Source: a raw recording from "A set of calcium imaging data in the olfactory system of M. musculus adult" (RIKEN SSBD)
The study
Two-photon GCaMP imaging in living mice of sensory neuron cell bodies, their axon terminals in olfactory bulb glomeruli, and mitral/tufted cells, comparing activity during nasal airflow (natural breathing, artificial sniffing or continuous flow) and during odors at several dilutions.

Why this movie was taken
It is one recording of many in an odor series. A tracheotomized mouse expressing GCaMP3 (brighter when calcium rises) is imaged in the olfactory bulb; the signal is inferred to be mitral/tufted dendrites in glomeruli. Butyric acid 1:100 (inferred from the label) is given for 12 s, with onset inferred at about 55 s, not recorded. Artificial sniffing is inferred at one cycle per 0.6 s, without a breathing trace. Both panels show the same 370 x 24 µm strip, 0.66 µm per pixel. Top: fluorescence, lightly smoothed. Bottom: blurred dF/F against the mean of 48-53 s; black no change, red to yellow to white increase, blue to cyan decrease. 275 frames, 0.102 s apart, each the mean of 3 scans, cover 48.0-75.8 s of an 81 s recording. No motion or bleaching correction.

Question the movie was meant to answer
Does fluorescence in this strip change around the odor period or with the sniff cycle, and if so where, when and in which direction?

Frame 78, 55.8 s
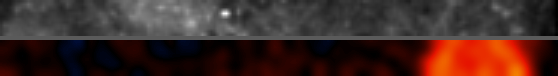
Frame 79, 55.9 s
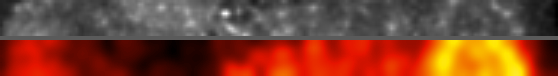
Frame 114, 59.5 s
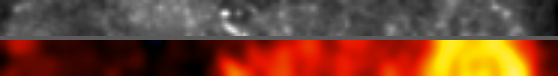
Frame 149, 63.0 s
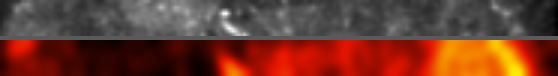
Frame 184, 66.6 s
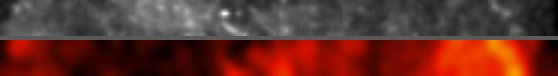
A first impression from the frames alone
One glomerulus leads its neighbours within every odor sniff, but not in air. Seen: the first territory rises one to two frames before the others at odor onset (55.7-55.9 s). It is already high at 66.8 s while the middle zone is only starting, and its last two pulses peak about 0.1 s early. Earlier measurement put the lead in the air rhythm at about 10 ms or less, and the odor lead recurs in three other trials. Known: in other work, higher-affinity glomeruli are recruited earlier in a sniff. Inference: odor shifts this glomerulus's phase within the sniff, so relative timing could carry information separate from amplitude. A fixed scan or tissue delay would also appear in air. Larger responses crossing a threshold sooner, or GCaMP3 saturation, could imitate part of the lead.

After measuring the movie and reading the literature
Odor makes one glomerulus pulse earlier each sniff
With butyric acid present, one patch of the mouse olfactory bulb brightened about a tenth of a second before the neighbouring zone in all 32 odor windows measured in four recordings of one field, but not consistently in plain air; odor- and patch-specific timing of this kind is already known.

What could not be tested comes first. There was no dilution series, other odor, no-odor trial or sniff trace, so neither equal amplitudes nor information coding could be examined. One part of the finding also failed: 'not in air' is untrue for the far end. There the leading territory is already 32 ms ahead in air (95% CI 21-43; 35 of 42 windows), and odor raises this to 83 ms (32 of 32).

Against the middle zone the finding holds. During odor the territory leads by 95 ms (92-98) in 32 of 32 two-cycle windows over 4 of 4 trials. In air the difference is -5 ms (-14 to 4): 19 of 42 windows lead, one by 60 ms or more. Odor traces shrunk to air size with air noise still return 95 ms, so such a lead would have been detected. In the first odor pulse, scaled to its own peak, the territory reaches half height 90-121 ms before the middle zone, 4 of 4 trials. The lead forms a plateau along the strip with a sharp border, as a glomerulus would.

The lead is mostly an advance of this one territory. On a clock fitted to the air rhythm it moves 71-84 ms earlier; the left end moves 21-41 ms earlier; the middle zone's small delay is within clock error in some trials.

Signal size in the readout does not explain it. Peak and trough are both early, desaturation leaves 86-100 ms, and imposed saturation makes under 4 ms. The raw pulse is not larger than the middle zone's. Yet the territory has the largest relative response, and one trial shows a weak link between lead and amplitude ratio (r 0.42). Sensitive receptors reaching threshold sooner therefore remain a live cause.

The air comparison has a weakness. The territory is dim in air. Its internal contrast shows no lead (-19 ms, -54 to 16; coherence 0.50), but edge subtraction gives an uninterpretable phase. About 90% contamination would be needed to hide the full lead.

Frame averaging and smoothing act equally on all zones and cannot create the relative lead, though they limit single-cycle timing.

Glomerulus-specific odor latency is established in PMC6397951, and odor advances mitral spikes by about 60 ms in PMC7378796. The probable source, Iwata et al. 2017, was not readable; its link to these files is inferred from topic (citation). Four trials of one field show a repeatable odor-linked phase shift. Its cause, its generality and its use as a code are untested.

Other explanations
1. Higher affinity or stronger drive crosses a biological threshold sooner. For: largest dF/F in G1. Not excluded; needs dilutions with equal amplitudes, which were unavailable. It is a route to the phase shift rather than an alternative; about 50% as a contributor.
2. Indicator saturation or display threshold. Against: normalised rise, early trough, desaturation. About 5%.
3. Scan or fixed delay. Against for the middle zone: absent in air with adequate power. For the left end, a fixed part of about 32 ms is possible, as it is present in air.
4. G1's air rhythm is largely diffuse light or neighbour signal. For: subtracting the right edge leaves coherence 0.38 and -202 ms; split-half map reliability 0.41. Against: bright minus dim pixels in G1 give -19 ms (-54 to 16; coherence only 0.50), and about 90% spill in phase with the middle zone would be needed. About 25%; weakens 'not in air', not the odor lead.
5. Motion. Sniff-locked spot shift in air is 0.04-0.10 px; not measured during odor, when the spot's brightness changes. About 3%.

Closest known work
Nearest opened: PMC6397951 (passages): odor onset latencies spread over about 150 ms and specific to the glomerulus; same kind of timing, but juxtaglomerular cells and onset rather than air-versus-odor phase. 
PMC7378796 (opened): odor advances putative mitral spikes (268.6 to 206.7 ms after inhalation), not putative tufted; patch recordings, same direction as G1. 
PMC6597857 (passages): artificial inhalation, two-photon; input latencies glomerulus- and odor-specific, M/T more diverse. 
PMC12236928 (passages): glomerular latency order swaps with odor; larger responses start earlier (supports rival 1). 
PMC8059884 (passages): cites Iwata 2017 and Spors 2006 for such latencies. 
PMC3610170 (passages): M/T imaging and airflow rhythm. 
Iwata 2017: not available. 
Left as new: only the paired air-versus-odor comparison for this one territory and odor, which the probable source may already contain.

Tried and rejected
Could not be run: dilution series, equal-amplitude comparison, other odors, no-odor trial, unaveraged scans, sniff trace. Came out against: G1 leads the left end in air; right-edge subtraction in air gives an uninterpretable phase. Rejected as explanations: amplitude and saturation, low power in air, ROI choice and zero clipping, fixed delay for the middle zone. Growth of the lead within a trial appears in one-cycle windows but mostly vanishes in two-cycle windows, so is not claimed. 
Processing: each frame averages 3 scans (0.102 s, about six frames per sniff), with light smoothing and 8-bit display. These blur all zones equally and cannot create a relative lead of 95 ms; they do limit single-cycle timing, and a lead is only resolved by fitting many cycles. The excerpt includes air on both sides of the odor. The blurred dF/F panel was not used for measurement.

